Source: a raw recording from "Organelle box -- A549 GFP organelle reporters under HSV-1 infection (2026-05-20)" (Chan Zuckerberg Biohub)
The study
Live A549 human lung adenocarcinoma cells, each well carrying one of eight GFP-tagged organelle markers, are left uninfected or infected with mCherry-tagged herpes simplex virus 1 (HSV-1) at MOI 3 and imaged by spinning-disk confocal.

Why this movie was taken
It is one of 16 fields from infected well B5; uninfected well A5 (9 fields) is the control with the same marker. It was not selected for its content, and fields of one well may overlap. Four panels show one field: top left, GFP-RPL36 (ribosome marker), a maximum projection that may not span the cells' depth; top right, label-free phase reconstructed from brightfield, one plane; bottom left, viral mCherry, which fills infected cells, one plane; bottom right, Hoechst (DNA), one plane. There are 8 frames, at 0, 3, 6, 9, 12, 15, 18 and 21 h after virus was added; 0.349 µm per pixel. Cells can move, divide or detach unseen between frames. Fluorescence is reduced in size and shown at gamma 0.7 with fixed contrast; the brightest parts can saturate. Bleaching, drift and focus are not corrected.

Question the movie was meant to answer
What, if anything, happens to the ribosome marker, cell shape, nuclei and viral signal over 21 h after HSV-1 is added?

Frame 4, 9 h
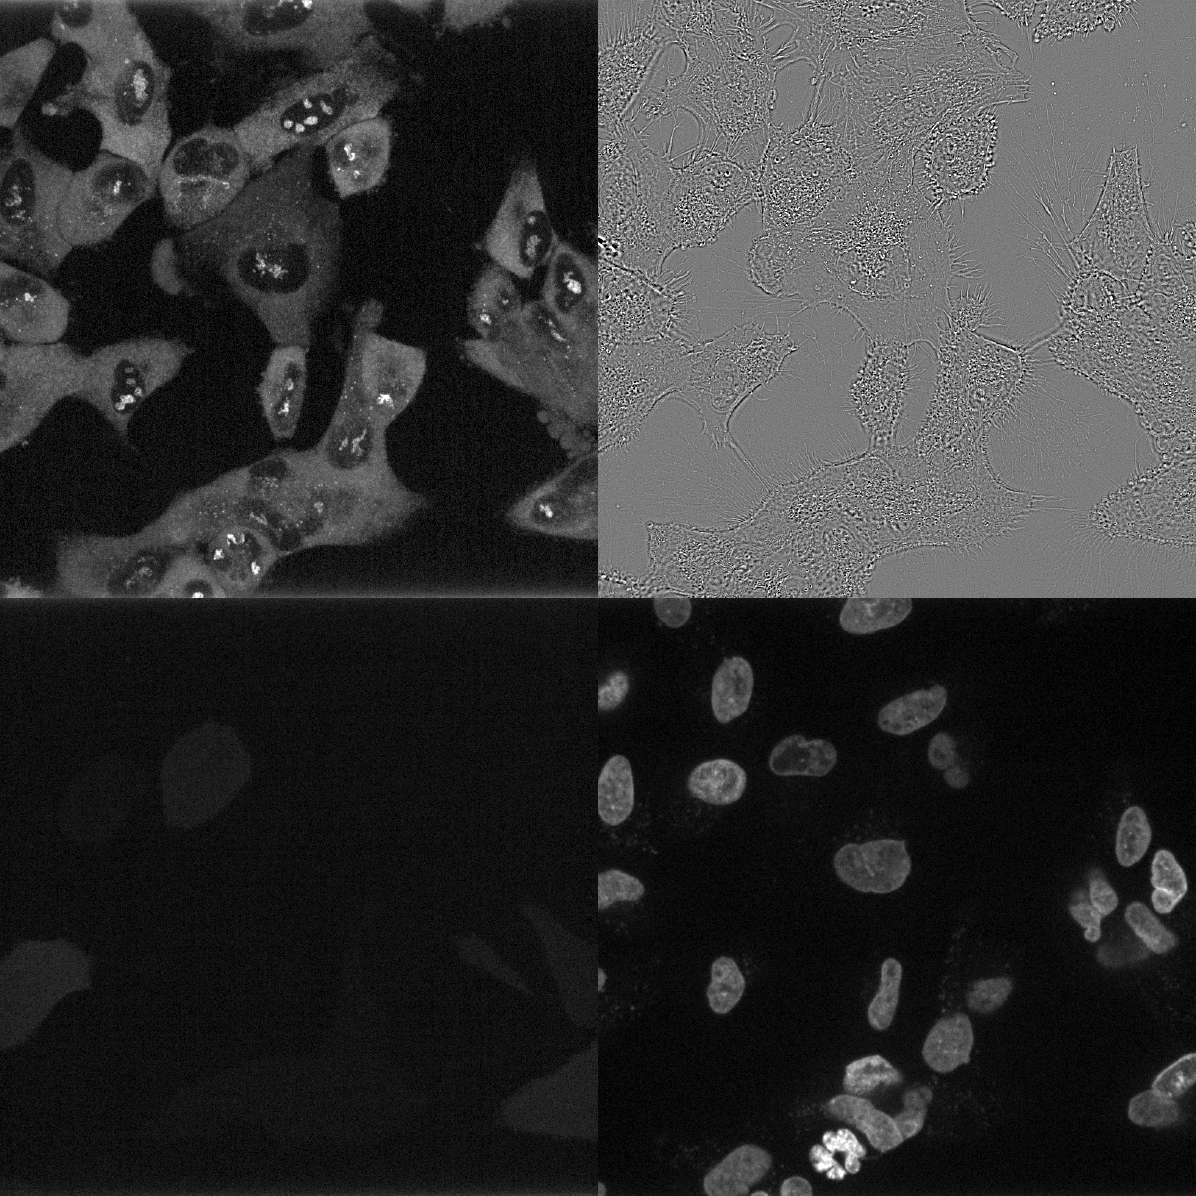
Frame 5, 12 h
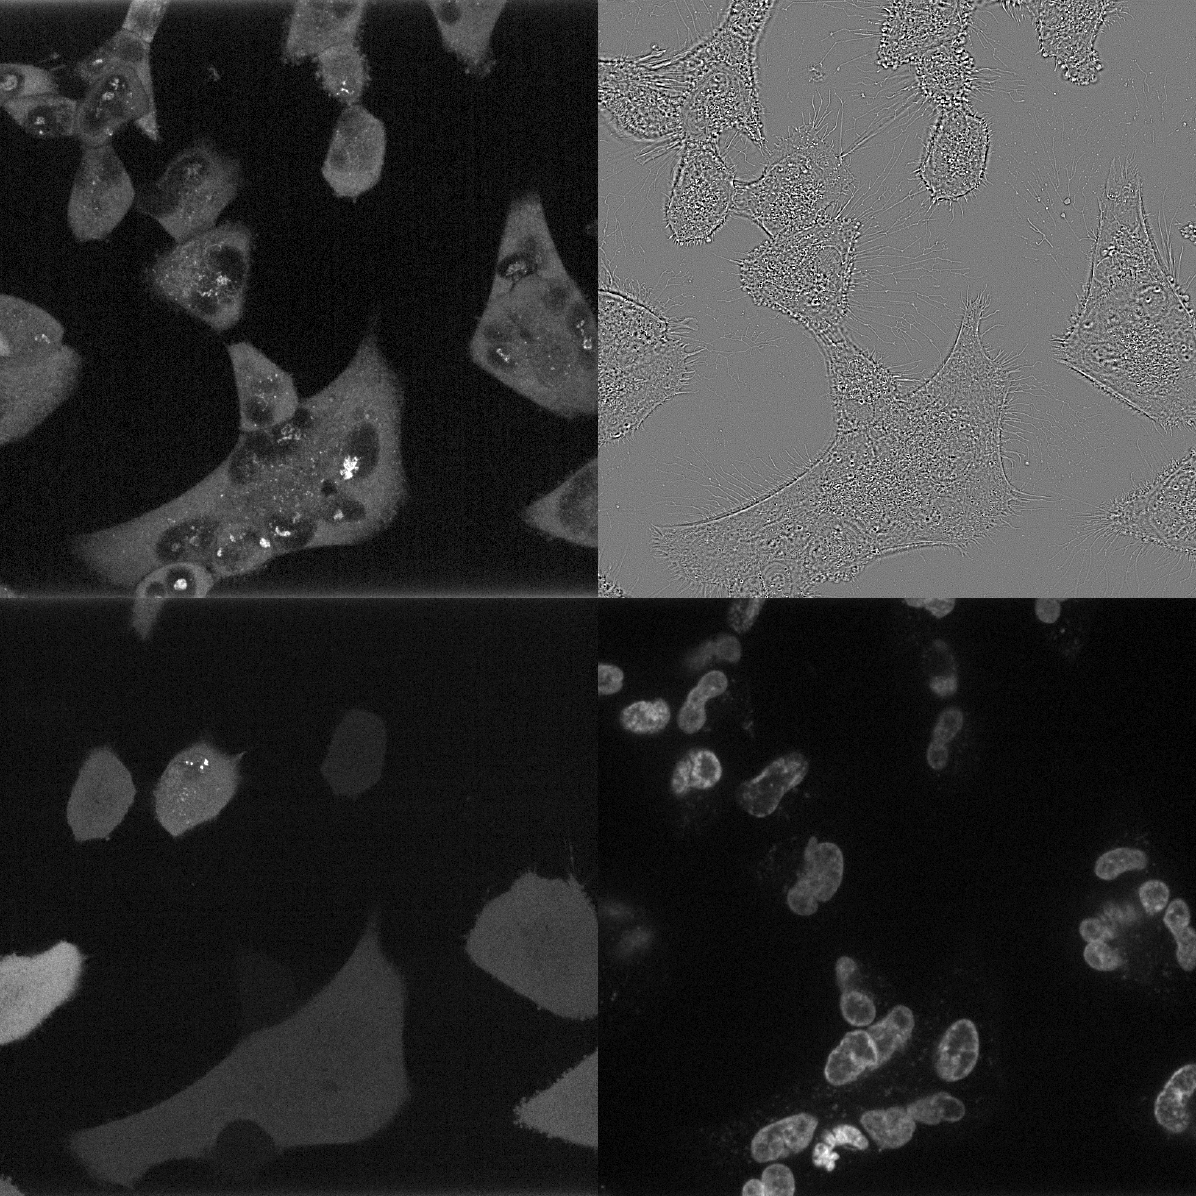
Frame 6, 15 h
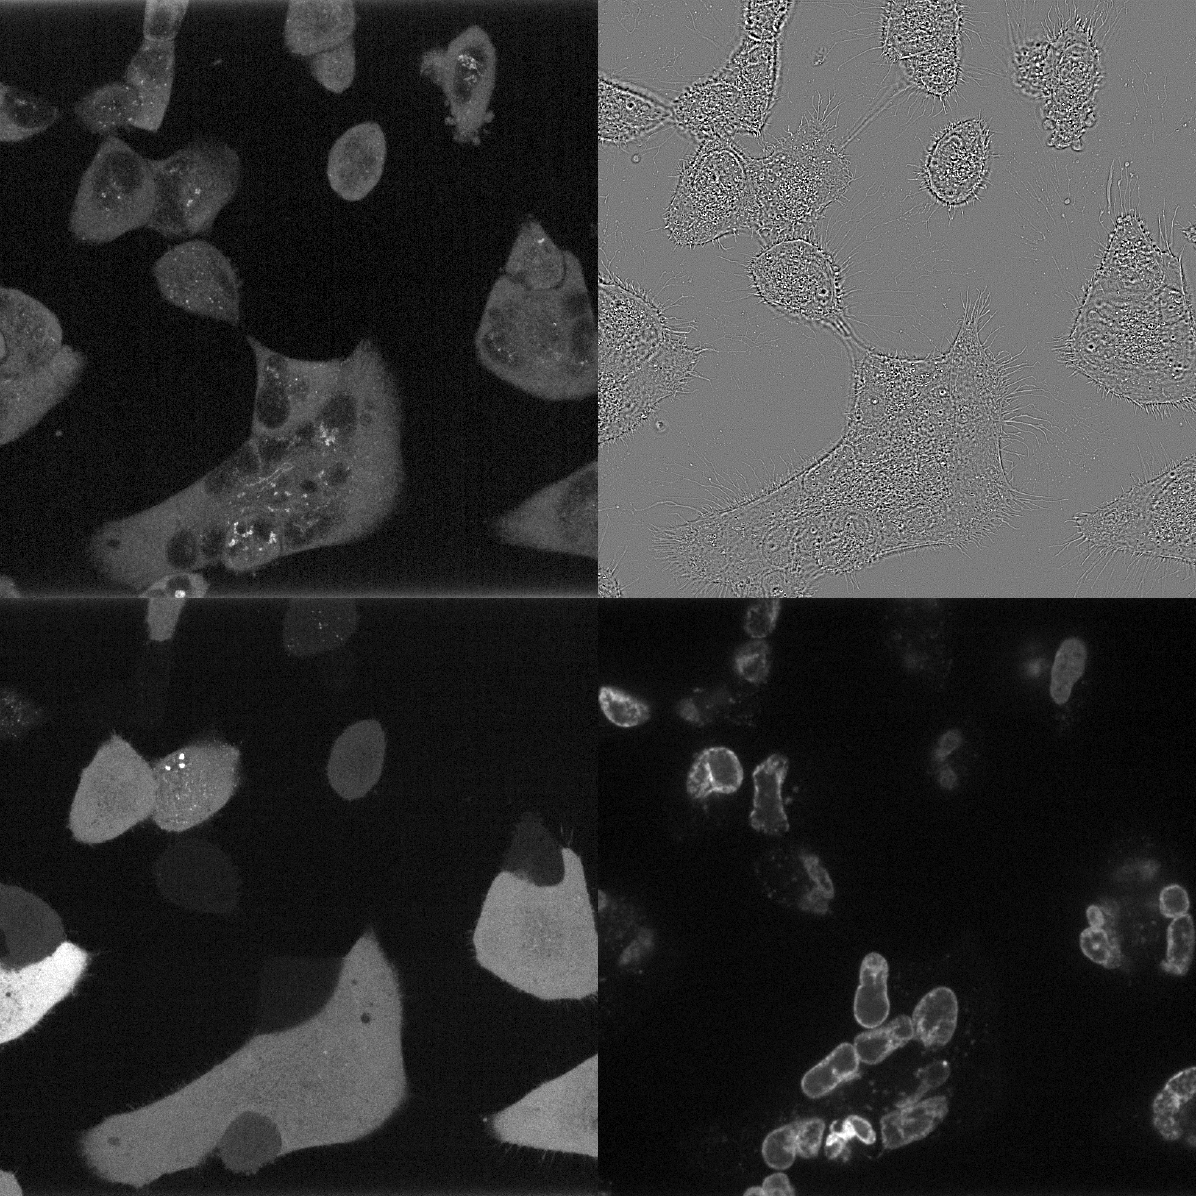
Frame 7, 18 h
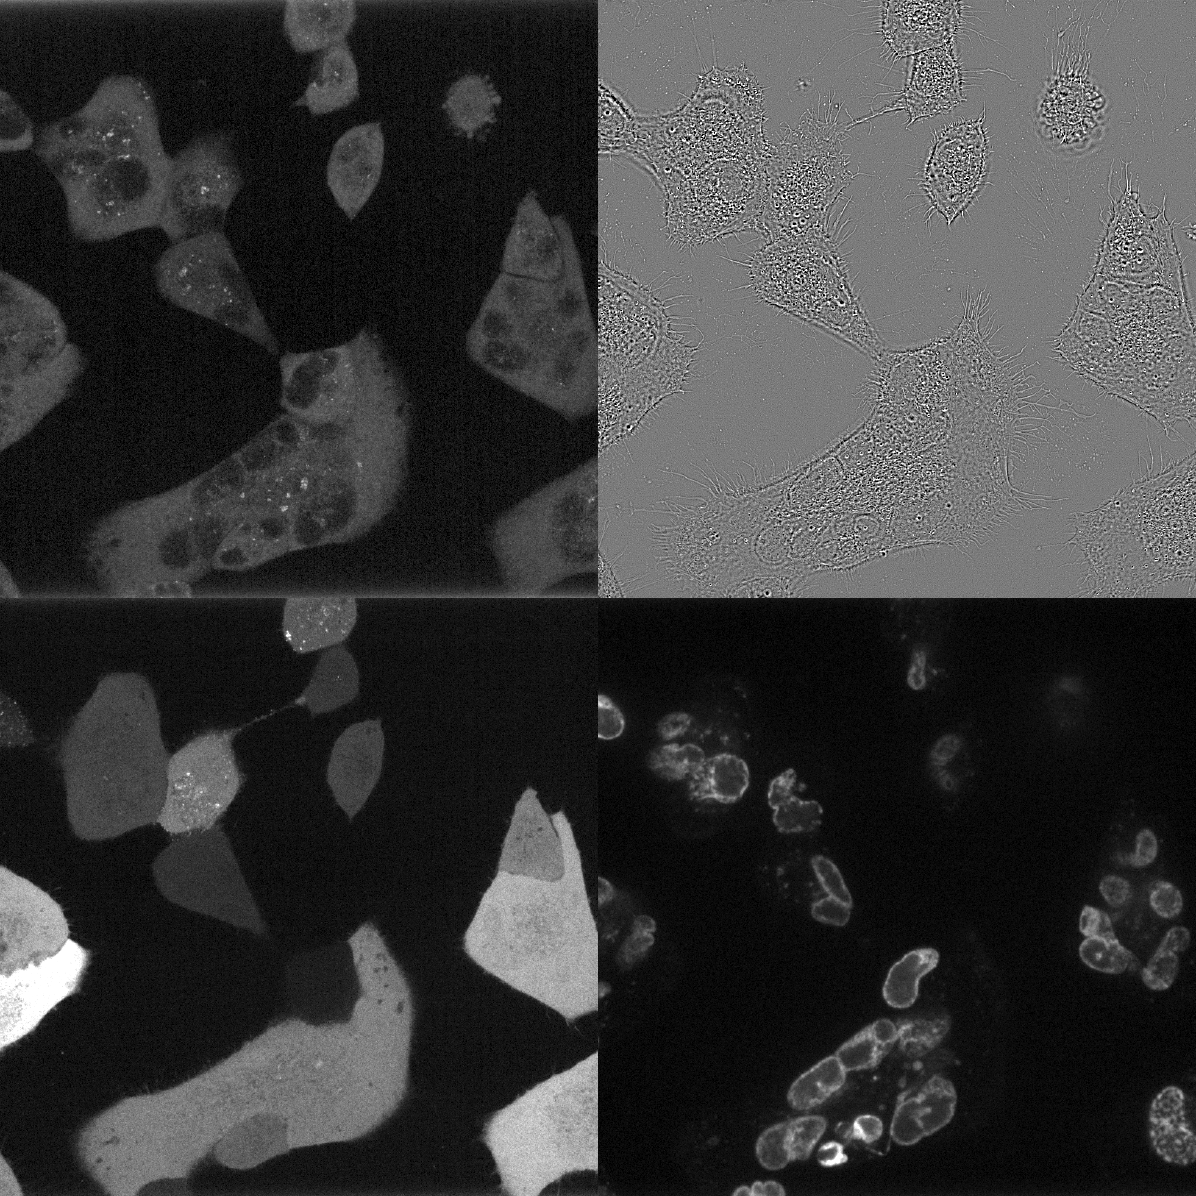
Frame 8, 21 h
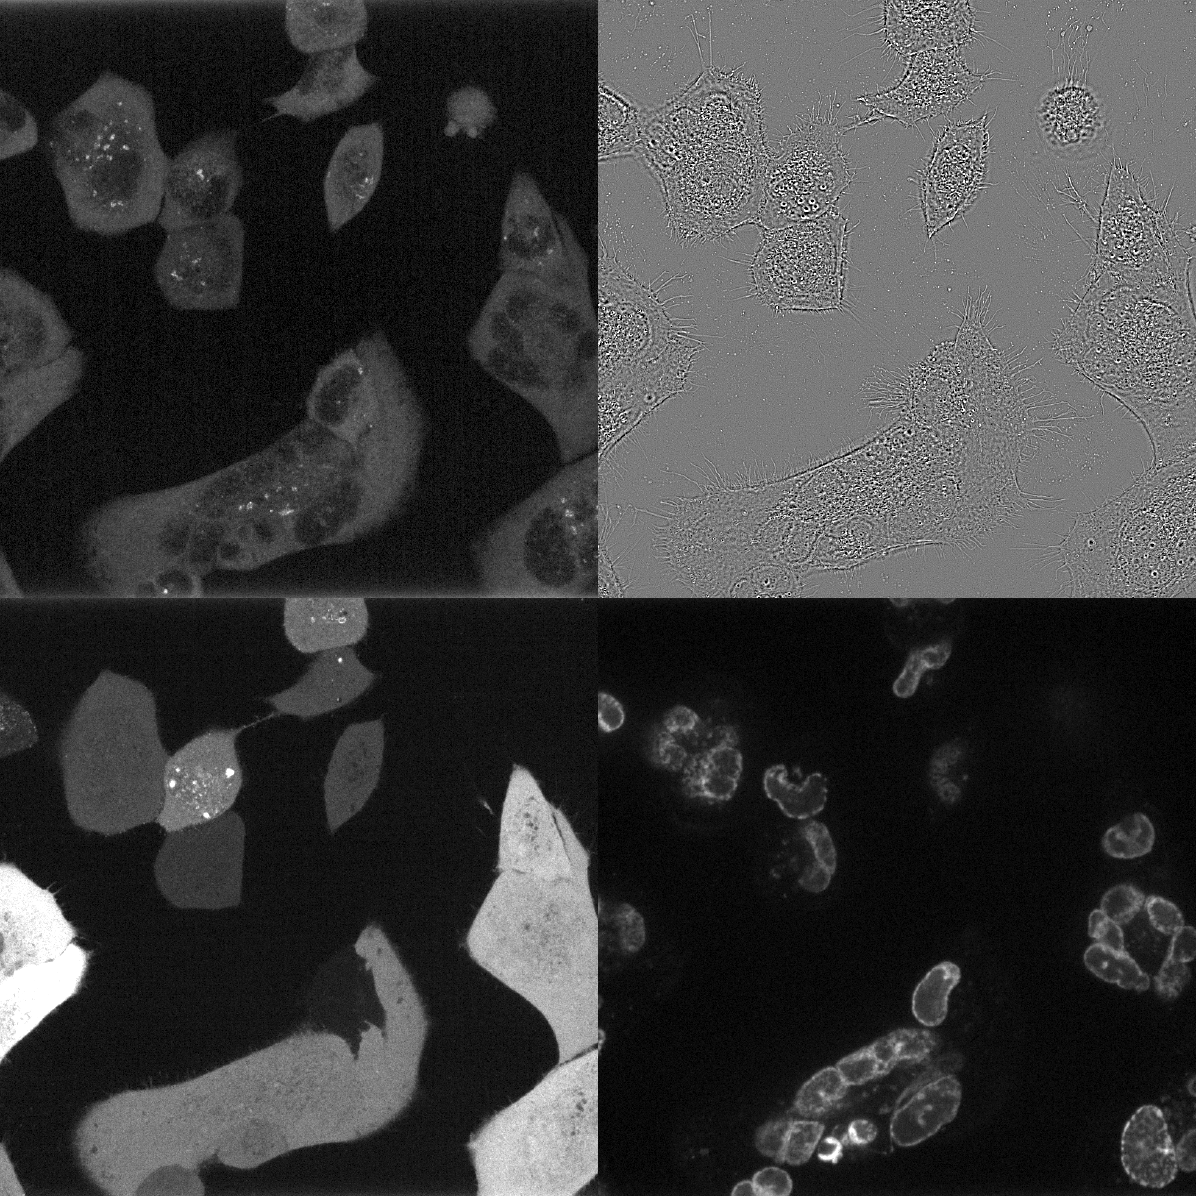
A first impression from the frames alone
A cell with very little viral reporter shows rimmed chromatin and keeps a border with a syncytium for 9 h. Seen: this cell touches the strongly mCherry-positive syncytium from 12 to 21 h, yet stays dim with a sharp step at the border. Its Hoechst signal is nonetheless rimmed from 15 h, as in the syncytial nuclei. Its faint signal was measured earlier as above background and slowly rising. Known: chromatin margination fits replication compartments, which form before much late expression. Inference: viral DNA replication may be advanced while reporter output is restricted, or contact stress may reshape the chromatin without full infection. Either would mean reporter level misclassifies nuclear state, and that contact alone does not cause fusion.

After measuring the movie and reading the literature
Dim herpes-infected cell with infected-looking nucleus stays unfused
One cell beside a giant fused cell makes little of the virus's red marker and gains almost none after 15 h, yet its DNA lies at the edge of its nucleus as in strongly infected cells, and the red marker shows no sign that the two cells mixed contents.

What cannot be tested here comes first: there is no stain for viral DNA or late protein and no dye-transfer test, and this is one cell in four frames.

What is seen. A small cell lies against a large mCherry-bright syncytium from 12 to 21 h. It stood free at 6 and 9 h with an elongated nucleus that can be followed by eye into the dim patch, so the nucleus is very probably its own. Its mCherry is absent at 9 h, then 13, 21, 23 and 23 units above background, against 77 to 303 in the syncytium. At 12 h the signal is flat across the cell, so it is not glow from next door; later, glow adds a few units. It is nearly level after 15 h rather than slowly rising.

Its Hoechst rim is strong in 3 of 3 late frames (1.86, 2.10, 2.01), insensitive to mask threshold, and none of 372 uninfected detections reaches it. At 12 h the score depends on the threshold, so onset is unsettled. Single planes mean projection did not create this.

What is inferred. Chromatin margination accompanies growth of replication compartments (PMC6832731), so advanced viral replication is likely. Contact alone has no support: 0 of 22 detections with almost no reporter near a bright cell pass the uninfected limit. That test is weak, being mostly at 12 h with about half clearly touching.

Is the mismatch unusual? Five other nuclei score above 1.5 at reporter 14 to 34 by 12 h, though the score has false positives at this level. Of 12 other followed cells, 3 level off, but at 91 to 108; 9 rise 1.9- to 14-fold. At 15 h or later none of about 13 other low-reporter nuclei passes the limit, but many are poorly focused and one looks rimmed by eye. So the low plateau is uncommon here, not shown to be unique.

The mCherry border is sharp at every frame and the dim cell gains nothing from 18 to 21 h, so open fusion is unlikely in the frames filmed. Dim-bright borders occur in 3 of 3 other infected fields, so the border is not special to this cell. Nectin-1 loss (stated in PMC5962101) is a possible cause, untested.

Nearest in print is PMC12153267: infected cells below a late-protein threshold with incomplete capsid maturation. Variable onset and level are also known (PMC5671993, PMC6570482). What is left is the live combination in one cell. I judge it a clear example of known heterogeneity: in this cell, low mCherry did not mean an unaffected nucleus.

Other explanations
1. Contact alone reshapes chromatin (about 6%). Against: 0 of 22 detections with reporter below 10 and a bright cell nearby exceed 1.38. Weak test: 19 of 22 are at 9-12 h, a few are the same cell or nucleus pair, and by eye only about half clearly touch the bright cell.
2. Nucleus belongs to the syncytium at another depth (about 3%). Against: traced from a free-standing cell; inside the dim patch in all later frames. Tracing is by eye at 3 h spacing.
3. Dim signal is only neighbour glow (about 2%). Against: flat 12 h profile with sharp edges. Glow does add a few units at 15-21 h.
4. Transient leak from the syncytium supplied the reporter (about 8%). For: it first appears at the first frame of contact. Against: no gradient at 12 h, no gain from 18 to 21 h.
5. Causes within the best explanation, not separable here: late or few-genome infection (about 30%), stall or abortion after DNA replication (about 20%), reporter-silent genome with normal late expression (about 15%), unassigned for the rest.
6. Focus or thickness as the main cause of low reporter (about 5%). A roughly 13-fold difference from a touching cell is large, but one plane cannot exclude a smaller part.

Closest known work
Nearest: PMC12153267 (opened in passages): HSV-1 Venus-Us11, HeLa at MOI 5; 25% of cells had the IE but not the late reporter at 24 h; cells below a late-protein threshold form B capsids with little C-capsid formation. Same: low-reporter infected cells with nuclear progress. Differs: sorted populations and electron microscopy, no live chromatin rim or syncytial contact in passages read.
PMC5671993 (opened in passages): mCherry-NLS HSV-1, live; onset differs by more than 3 h at MOI 5; replication-compartment size varies. Differs: no late chromatin versus low plateau in passages read.
PMC6570482 (opened in passages): extreme variation in viral expression and abortive cells; sequencing at 5 h.
PMC6832731 (opened in passages): chromatin margination concurrent with replication-compartment growth, live with Hoechst/H2B; its Figure 1 caption suggests the same nuclear state. Differs: no low-reporter class.
PMC5962101 (opened in passages): HSV-1 fusion; states infected cells downregulate nectin-1 and fusion needs accessory proteins. Differs: no live dim-cell border in passages read.
PMC7948757 (opened in passages): two reporters to stage single cells.
PMC4810564, PMC9241892 (not opened, abstracts): superinfection exclusion of virions, not cell fusion.

Left as new: one live cell in which a very low, level reporter, a strong rim and an unfused border with a syncytium occur together.

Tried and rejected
Raw-data handling: mCherry and Hoechst are single planes, so projection or averaging cannot have made the step or the rim. A single plane could affect rim score and reporter by focus. The GFP projection is used only as support. Gamma was inverted; clipping at the black point slightly biases the lowest levels. Four frames at 3 h spacing cannot show brief fusion or exact onset.

Results against the reading: (a) my first statement that the nucleus was probably rimmed at 12 h is withdrawn as threshold-dependent. (b) The rim score has false positives: at 6-9 h four nuclei with reporter under 10 score 1.52-1.58, and several look ordinary by eye; only one of the five low-reporter early nuclei (2.21) matches this cell's late scores. (c) It misses cases: rim rises only weakly with reporter (median 1.31 above 200 units, 53% over 1.3). (d) The late low-reporter comparison has few well-focused nuclei. (e) The contact test is mostly early, with only about half clear contacts. (f) Some background estimates failed (uninfected 95th percentile 16 units), so near-zero classes are approximate. (g) Comparison cells were hand-picked and hand-placed; 8 of 12 were checked in pictures. (h) GFP shows no clear junction dip at 21 h.

